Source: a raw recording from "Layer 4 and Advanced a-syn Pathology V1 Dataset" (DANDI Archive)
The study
Alpha-synuclein preformed fibrils, which seed Lewy-like aggregates, were injected into mouse primary visual cortex (V1). Neuronal calcium was then imaged in vivo to follow layer 4 activity 3-6 months after injection and, in a different mouse line, activity at an advanced stage of pathology.

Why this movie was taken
It is one of many recordings in the collection, not chosen for what it shows. Live Scnn1a-Cre:GCaMP8s mouse 1845, 3 months after injection; the file does not say whether it received fibrils or was a control. The run is labelled DG, read as drifting gratings; stimulus times are not stored. Two-photon imaging of GCaMP8s, targeted mainly to layer 4 excitatory neurons; it brightens when they fire and does not label aggregates. Left: fluorescence, fixed contrast. Right: dF/F in the same field against each pixel's 30th percentile in this clip, 0% (black) to +74% (white); fine speckle is noise, embossed edges are tissue motion. 150 frames, 0-59.6 s of an excerpt (raw frames 392-991 of 1500, 10 Hz, 4 averaged per frame, so 0.4 s each). Rigidly aligned and smoothed; bleaching not corrected. Scale not recorded; orientation may be rotated or mirrored.

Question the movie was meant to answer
Which labelled neurons change in calcium signal during the visual stimulation run, when, and are the changes isolated or shared across the field?

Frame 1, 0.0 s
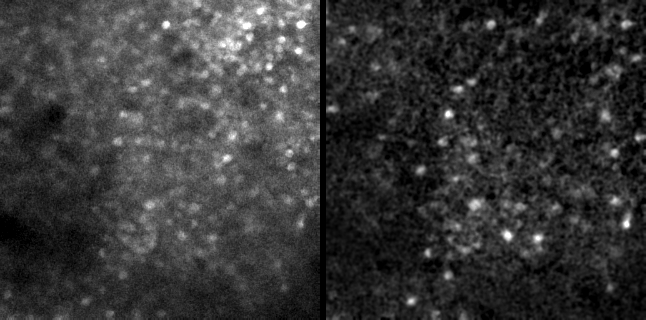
The layer 4 excitatory neurons of V1 are caught here mid-run in a sparse, scattered state of activity: a dozen or more cell-sized spots stand well above their own low baselines in dF/F, while the tissue between them is only modestly raised, by about 10%. These neurons receive visual input from the thalamus, amplify it through local recurrent excitation under inhibitory control, and pass it on, largely to layer 2/3. Spikes open voltage-gated calcium channels, and GCaMP8s reports the resulting calcium rise in the soma, outlasting the spikes themselves. In mouse V1, drifting gratings usually drive different, intermingled subsets of cells as direction changes.

Two neighbouring neurons are among the most strongly raised, next to many quiet ones, so single cells stand out from whatever modest signal the field shares. The densely packed cells that are brightest in raw fluorescence mostly show little dF/F, so their brightness probably reflects indicator expression, resting calcium or clearer optics rather than current firing. The dark patches may be blood-vessel shadows.

The run can test whether cells fire singly or together. Fibril-seeded alpha-synuclein might disturb that balance, but this animal's treatment is unstated and aggregates are unlabelled. Without stimulus times, and with firing possibly begun before the excerpt, these signals cannot yet be called visual responses.

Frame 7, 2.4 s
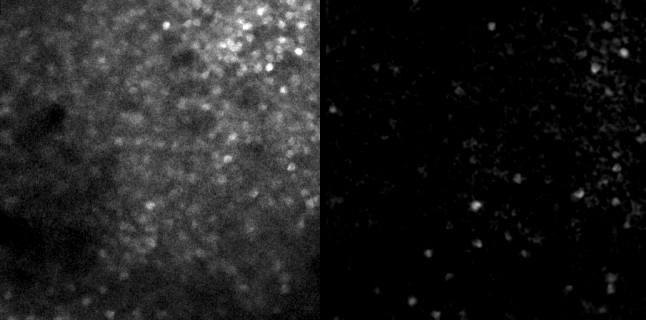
Activity is passing from one set of layer 4 neurons to another within seconds. The two neighbouring neurons that led at the start decline over about 2 s, one steadily and the other with a partial second rise near 1.2 s, as expected when firing slows and calcium is pumped out and rebuffered. A neuron some distance away, quiet at 0.8 s, is strongly raised by 1.2 s, then declines from 2.4 s. Another stays raised throughout, so it is probably still firing. These different time courses suggest individual drive, perhaps changing visual input, though no stimulus onset can be assigned.

A shared change is layered on top: the tissue between cells brightens around 1.2-1.6 s, then the whole field loses about 17% of its fluorescence by 2.4 s. Cells in the densely labelled region keep standing out because the fall is proportionally smaller there. Neuropil, the axons and dendrites, may have quieted. Slight axial tissue motion is not excluded, but the fine pattern of the tissue survives the drop, which gives a focal shift little support. Somata dim with their surroundings, so their fall is not by itself proof of silencing.

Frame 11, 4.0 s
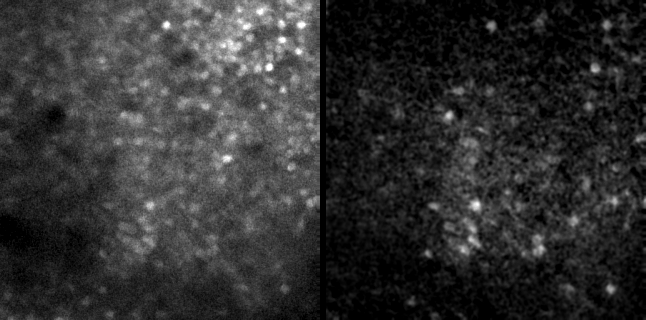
Several layer 4 neurons raise their calcium while the tissue around them recovers from the dip at 2.4 s. One neuron toward the middle of the field, active at the start and quiet in the dip, re-emerges at 3.2 s and strengthens through 4.0 s, a stepwise build-up that fits renewed spiking. A close pair appears at 3.6 s and stays up. The neuron raised since the start peaks around 3.2 s and remains active. In the densely labelled region one cell fades early while another, first seen in the dip, holds as the field recovers, so it was not visible merely because of the dip.

Just beyond that persistent neuron, a local cluster brightens together from 3.2 s. Shared thalamic or recurrent input could recruit neighbours this way, but some of its cells show streaked, edge-like signals, which point partly to movement.

The background returns unevenly, strongest centrally and weak near the field margins. The dark, probably vascular shadow seems to shrink as this happens, but only because the tissue around it brightens: relative to its surroundings it keeps its shape, so it is no evidence of a focal shift. Returning neuropil activity is a plausible source of the recovery.

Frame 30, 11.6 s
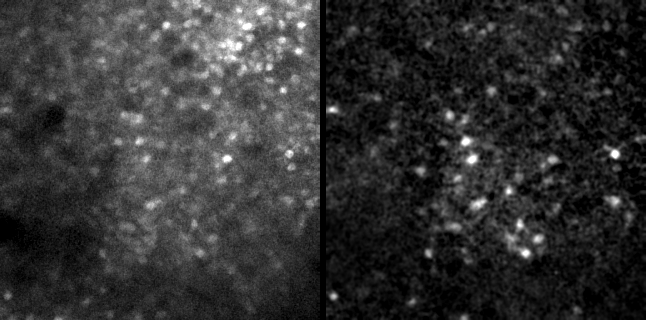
Layer 4 activity has moved to a partly new set of neurons, and by 11.6 s it is a strong but sparse ensemble. In the densely labelled region one cell jumps from near baseline at 4.0 s to a strong rise at 4.8-5.2 s and is low again by 6.4 s, while a second peaks about 1 s later, as separate brief bursts would produce. A neuron near a field corner switches on at 6.0 s and stays raised. At 9.2 s two other neurons are prominent; one declines by 10.4 s, while the second, already bright in raw fluorescence, fades more slowly. By 11.6 s a neighbouring pair, a cell near the field margin and a small group around the earlier close pair are raised together. Several cells active at the start, including the margin cell, are active again or still, so the ensemble mixes recurrent members with recruits, probably through shared visual or recurrent drive.

The cluster that brightened around 3.2-4.0 s has largely faded. Field-wide signal crests near 1.6, 5.6-6.0 and 9.6 s, about 4 s apart, falling abruptly after each. Such regularity would fit neuropil driven by stimulus cycles, although no stimulus clock confirms it; embossing at 8.0 s shows that some motion is present too.

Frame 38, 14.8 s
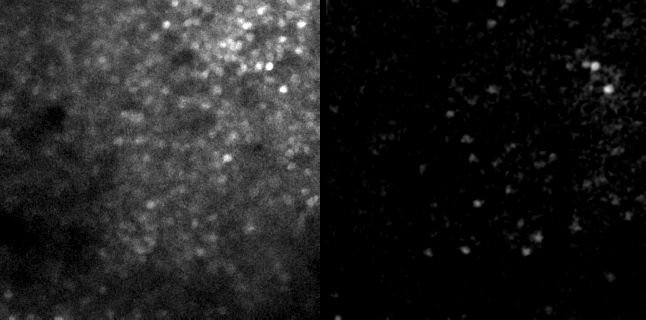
The layer 4 ensemble holds for about a second, changes membership, and then dims almost everywhere at once. The neighbouring pair stays raised through 12.8 s and weakens by 13.6-14.0 s. Meanwhile a central cell and one member of the small group strengthen at 12.8 s, so these neurons probably receive partly different drive. Near the field margin, the strongest cell fades as the cell beside it rises by 13.6 s.

Between-cell signal climbs at 13.2-13.6 s, first around the small group and then more widely, and the field then loses about 17% of its fluorescence by 14.4 s. This crest keeps the 4 s spacing of the earlier ones, which favours a recurring shared input to neuropil. As at 2.4 s, somata dim with their surroundings, so the drop does not establish silencing of individual cells.

Against this dimming, the densely labelled region becomes active in sequence: one neuron, rising from 13.2 s, peaks at 14.0 s and is low again by 14.8 s, when its immediate neighbour and another nearby cell are strong. Their staggered timing, beginning before the drop and visible in raw fluorescence, is probably real local firing.

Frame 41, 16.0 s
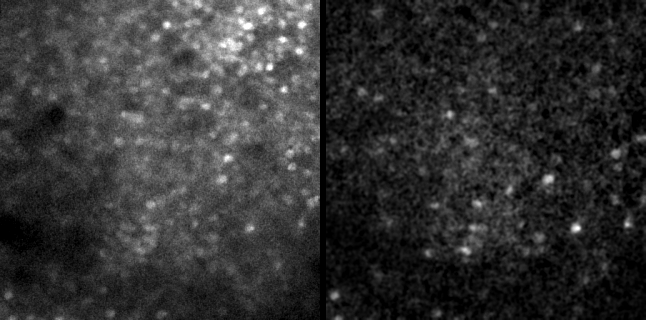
Layer 4 is handing activity from the densely labelled region to a different scattered set of neurons while the surrounding tissue recovers from its dip. The dense-region cells fade from 15.2 s and are near baseline by 16.0 s, as the between-cell signal bottoms out at 15.2 s and then returns, strongest centrally.

The dense-region cells were probably firing rather than brought into view by a focal shift. They rose one after another, two of them from before the drop, and of the three only one had also been raised in the 2.4 s dip. They fade while the field is still dark, so their signal does not simply follow the dip.

The new set is further evidence of spiking. Two well-separated neurons appear at 15.6 s and strengthen by 16.0 s, well above their surroundings, and a third near the field margin rises with them. A more central neuron instead peaks at 15.6 s and weakens, so the responses are not uniform. The shared recovery may reflect neuropil input returning.

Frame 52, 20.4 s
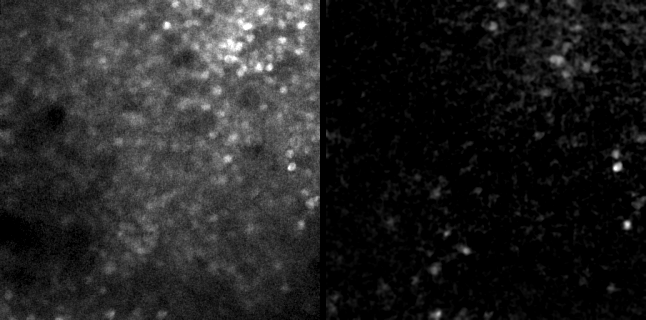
Layer 4 activity swells in the centre of the field, then contracts to a few neurons. At 16.8 s neuropil and several somata brighten together centrally, which fits shared thalamic or recurrent input. By 17.6 s the between-cell signal is more even and at its crest, again 4 s after the last. One of the two well-separated neurons from 15.6 s has nearly faded and the other is dimming, so their decline begins before the next field-wide drop.

That drop arrives by 18.4 s and largely persists to 20.4 s, longer than the earlier dips. The dense region again stands out slightly, as before because it dims proportionally less. Widespread silencing remains unproven.

Some neurons clearly follow their own courses. A dense-region cell is already rising at 17.6 s, stays strong to 18.8 s and fades by 19.6 s; starting before the drop makes firing more likely here. A neuron near the field margin stays raised throughout and strengthens to 19.6-20.0 s. Closer to the dense region, another, moderately raised at 16.8-17.6 s and lower at 18.4-18.8 s, brightens strongly by 19.6 s, also in raw fluorescence, so it is probably driven again rather than newly recruited.

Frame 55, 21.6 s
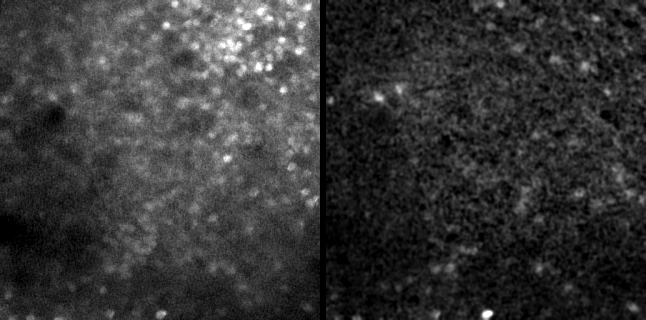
Layer 4 activity moves to new neurons as the field comes out of its long dip. The two neurons strongest at 20.4 s, including the one that brightened near 19.6 s, weaken by 20.8 s while the surrounding tissue is still low, and are far down by 21.2 s. Their fall precedes the recovery, so it probably reflects slowed firing and calcium clearance.

The clearest recruit is a neuron at the opposite field edge: it is modestly raised at 20.8 s, holds at 21.2 s and climbs sharply by 21.6 s, also in raw fluorescence. This fits a renewed burst of spikes. A pair beside the vascular shadow appears only at 21.6 s. At least one of them was also active near 10-11 s, so repeated shared input is plausible.

Between-cell signal returns broadly from 21.2 s and crests at 21.6 s, once more 4 s after the previous crest. A recurring input reaching the neuropil explains this timing better than irregular tissue movement would.

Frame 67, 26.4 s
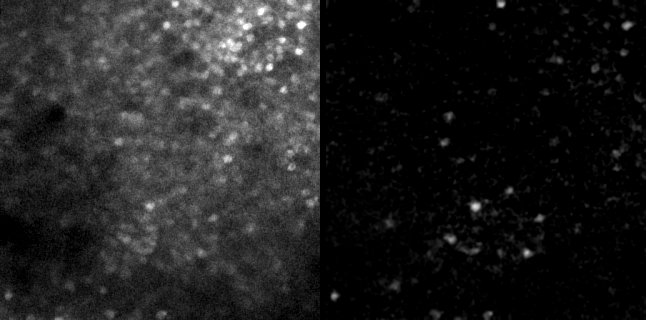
Layer 4 builds a new local ensemble in the central and lower field over about two seconds. The field-edge neuron strong at 21.6 s stays up at 22.4 s, then fades as other scattered cells take over. By 24.8 s a central neuron, a lower one and two distant cells, one in the dense region, are strong. At 25.6 s several more somata near the lower neuron join, with raised signal between them. Shared thalamic or recurrent input probably recruits this group, though the staggered onsets show its members are not driven identically. The field crest at 25.6 s keeps the 4 s spacing of the earlier ones.

Two more neurons of the group jump at 26.0 s, while the field is still bright. One of them remains the strongest there at 26.4 s, also in raw fluorescence, after the field has fallen abruptly. Because its rise came before the drop, new firing is much more likely than a shift into focus.

The drop dims somata and their surroundings together, so it exaggerates the decline of the ensemble's other members. A shared input ending could quiet the neuropil this way, here and in the smaller dip at 22.4 s.

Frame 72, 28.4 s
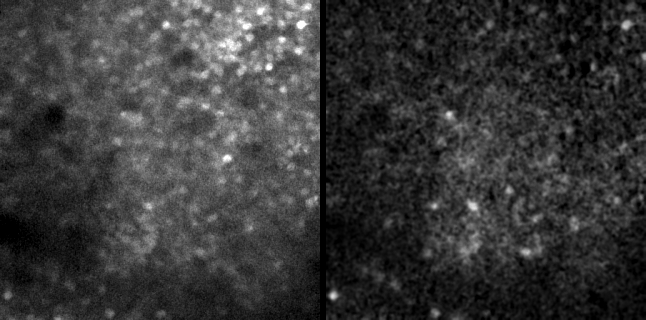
Layer 4 activity reappears partly in the same neurons after a deep, field-wide dip. From 26.8 to 27.2 s the ensemble members and the between-cell signal fall together, leaving the field about 24% dimmer than at 25.6 s, but several of the same somata remain faintly above baseline. The strongest member of the lower ensemble at 26.4 s begins to rise at 27.6 s, while its surroundings are still low, and is raised again by 28.0 s. Sustained or renewed spiking would explain this.

The dip leaves the fine tissue pattern much as it was, so a large focal shift is unlikely, although a small one is not excluded. Central and lower neuropil keeps brightening to 28.4 s, so shared thalamic or recurrent input probably contributes to the recovery.

Recovery differs between cells: an upper-central neuron and a dense-region cell strengthen at 28.4 s, as a lower ensemble member fades into the raised neuropil.

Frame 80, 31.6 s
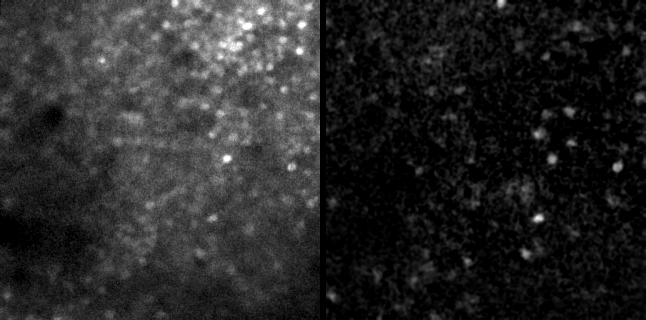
Layer 4 shifts its active set from the central and lower ensemble toward neurons nearer the dense region, as the shared background fades. A second dense-region cell is strong by 29.6 s and stays so to 30.4 s while the between-cell signal falls, and the strongest lower neuron also outlasts that fall. Both are probably still firing. Both weaken by 31.2 s, the dense-region cell more.

The sharpest recruit, between centre and dense region, is near baseline at 30.0 s and intense at 30.4 s, as a burst would produce. Two more central cells jump in the same 0.4 s, a brief moment of shared recruitment. The sharpest recruit was already bright in raw fluorescence, so a high resting signal does not mark a cell as inactive. Neighbours join by 31.2 s with a lower neuron; most weaken by 31.6 s as a cell near the field margin strengthens. Local recurrent drive could link them, but the later, staggered members argue against one uniform response.

The background fades after a crest near 28.4-29.2 s, with a smaller rebound at 31.2 s. Quieter neuropil is plausible, though motion is not excluded.

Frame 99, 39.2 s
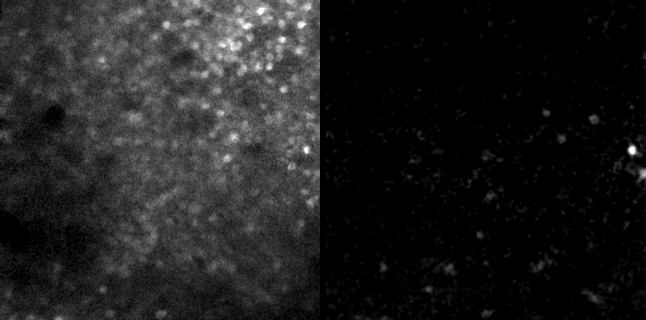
Layer 4 activity thins out over these seconds, then a new neuron fires strongly against a very quiet field. Most of the group active at 31.6 s has faded by 32.8 s, and clearly raised cells drop from about 15-20 at 29-31 s to about five. The fine pattern of the tissue between cells also changes near 31-33 s and stays changed, unlike in the brief dips, so a small lasting focal shift probably removes some cells from view and part of the thinning may not be silence.

The strongest lower neuron also weakens, but is bright again at 34.0 s and declines more gradually through 35.2 and 36.8 s, so it was probably driven a second time. Some of its neighbours reappear at 34.0 s, but paired bright and dark edges among them point partly to movement. At 35.2 s a cell at the edge of the dense region stands out faintly, almost alone.

Between-cell signal crests at 33.6 and 37.2 s, still near the 4 s rhythm, then falls sharply by 38.0 s and stays mostly low.

By 39.2 s a margin neuron, not evident at 38.0 s, is intense in both dF/F and raw fluorescence, as a spike burst would produce. A second signal beside it, cut by the field edge, rises with it but is less certain.

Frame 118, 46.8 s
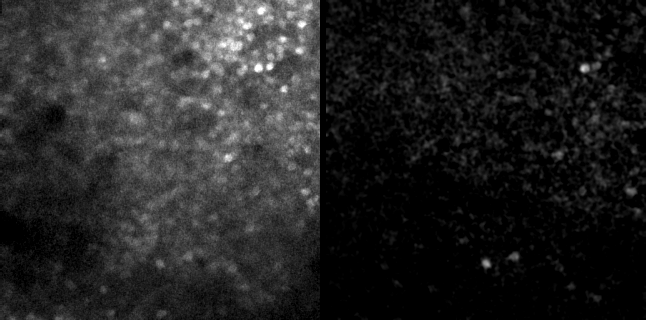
Layer 4 moves from one isolated margin burst to slower recruitment of scattered neurons over a fluctuating background. The margin neuron has lost most of its rise by 40.0 s, but rises again by about 41 s to roughly half its peak, holds to 42.4 s and only then decays to baseline by about 45 s. The signal beside it falls and returns in much the same way, so it is probably a second active neuron sharing a renewed input, not a simple clearance after one burst.

A neuron between centre and dense region is strong at 40.8 s, near baseline at 42.8 s, strong again at 43.6-45.6 s and low by 46.8 s, which suggests two firing episodes. A more central cell is active around 42 s. A cell at the dense region's edge stays faintly raised from 41.6 s, then jumps at 45.6 s, also in raw fluorescence, so its firing probably intensified.

Neuropil signal crests at 40.8 s, dips at 44.4 s and rebounds at 45.6 s, perhaps with shared input. By 46.8 s it has fallen mainly in the lower field, where two neurons newly stand out; the stronger was already slightly raised while the background was high, so firing is the likelier cause.

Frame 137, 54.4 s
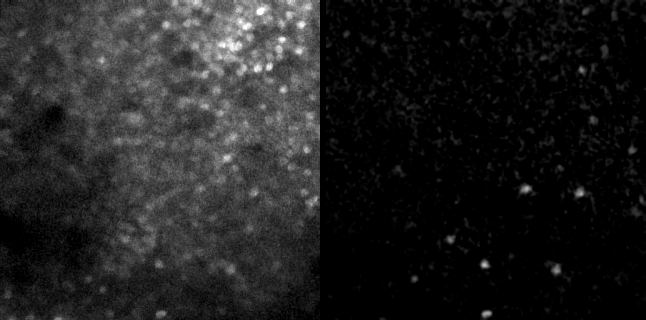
Layer 4 now holds a small lower ensemble active for several seconds, rather than passing activity on at once. The stronger of the two lower neurons seen at 46.8 s intensifies by 48.0 s and stays raised through 54.4 s, while its neighbour fades. A cell at the lower field edge, low at 47.2 s, is strong from 47.6 s and stays raised. Both persist as the background rises and falls, so sustained or repeated spiking is likely.

Other neurons keep their own timing. One between centre and dense region peaks at 49.2-49.6 s, weakens by 50.4 s, peaks again at 52.0 s and is gone by 54.4 s, probably two firing episodes. A further lower cell joins by 51.2-52.0 s with several neighbours, perhaps through recurrent input, though streaked signals there suggest movement.

Shared signal crests at 49.6 and 53.2 s and has collapsed by 54.4 s. Two neurons then stand out, but both had been climbing for about a second, while the background was still high, so they are probably firing and not merely coming into focus.

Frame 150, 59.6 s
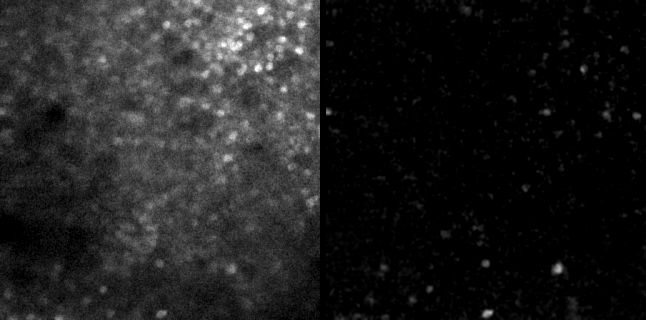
Layer 4 ends the excerpt with its lower ensemble losing members after a brief field-wide rise. The central neuron raised at 54.4 s persists through the changing background, peaks around 56.8-58.0 s and is nearly at baseline by 59.6 s, so it was probably firing rather than merely shifted into focus. The long-active lower neuron is strong at 55.2 s, then weakens, and its neighbours are transient. The field-edge cell stays raised throughout, which suggests sustained or repeated spiking.

Neuropil signal surges at 56.8 s, as a margin neuron appears and then stays raised, and has mostly fallen by 57.2 s before flickering to the end. Another lower cell declines from 54.4 s, rises briefly at 57.2 s and strengthens at 59.2-59.6 s. These changes do not run opposite to the background, so the cell is probably firing again.

Across the run, individual neurons keep separate timing beneath a shared fluctuation that crests about every 4 s, from 1.6 s to 56.8 s. Such regularity favours a repeating input, probably the gratings, but without stimulus times visual drive remains unproven, and the movie cannot show an effect of fibrils.

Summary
Layer 4 excitatory neurons in V1 receive thalamic input, amplify it through recurrent excitation under inhibition, and relay it to layer 2/3. Their spikes admit calcium, which GCaMP8s reports with some delay in decay. Here a small, changing minority was active at any moment. Scattered cells were raised at 0.0 s, a strong ensemble formed at 11.6 s, a field-edge neuron fired strongly at 21.6 s, and a central and lower group built up by 25.6-26.0 s and partly returned at 28.0-28.4 s. After about 32 s far fewer cells stood out. Part of that thinning is probably a small lasting focal shift near 31-33 s, when the fine tissue pattern changed for good, and overall fluorescence also declined slowly. A margin neuron burst at 39.2 s and rose again near 41 s. From 47.6 s some lower neurons stayed raised for seconds, and the edge cell still was at 59.6 s.

Beneath these events the whole field rose and fell, cresting about every 4 s from 1.6 s to 56.8 s, with falls of about 17-24% after the largest crests. Neuropil following a repeating input is the likeliest source. The apparent change in the vascular shadow comes from the dimming itself and does not show axial motion.

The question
The movie answers this partly. It shows which neurons change and when: the field-edge cell at 21.6 s and the margin cell at 39.2 s are the clearest, bright in raw fluorescence while most of the field is not. Changes are both isolated and shared: single cells and small local groups keep their own timing (11.6, 25.6, 30.4-31.2 s), over field-wide fluctuations. The dense-region cells at 13.6-14.8 s rose one after another, two from before the field dimmed, so they probably fired. The 4 s rhythm suggests the shared part follows the grating sequence, but without stimulus times no change can be called a visual response, and unknown treatment rules out any conclusion about fibrils.

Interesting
First, the 4 s rhythm. It is far more regular than chance, and the same period appears in several other recordings of this collection at a similar point on the recording clock. In layer 2/3 of mouse V1, neuropil responds to gratings more reliably than somata and is coherent across the field [PMC5519560]. I am fairly sure of the rhythm and less sure of its cause: the change is nearly the same fraction in bright and dim tissue, so an optical or blood-related modulation could contribute. Stimulus times and a calcium-insensitive reference would decide.

Second, what appears to be the same neuron at the lower field edge is strong at 21.6 s and again from 47.6 to 59.6 s, with weaker episodes near 37 and 41-45 s. It could prefer a repeated grating direction, or be spontaneously active. I am fairly sure of the recurrence, not the cause; stimulus-aligned repeats with running and pupil tracking would test it.

Third, the densely packed bright cells often show little dF/F, yet some bright cells fire. Brightness may mean high expression, raised resting calcium or clearer optics. Confidence in any one is low; lifetime imaging with a suitable calcium sensor, plus post-mortem staining for GCaMP and phosphorylated alpha-synuclein, would help.

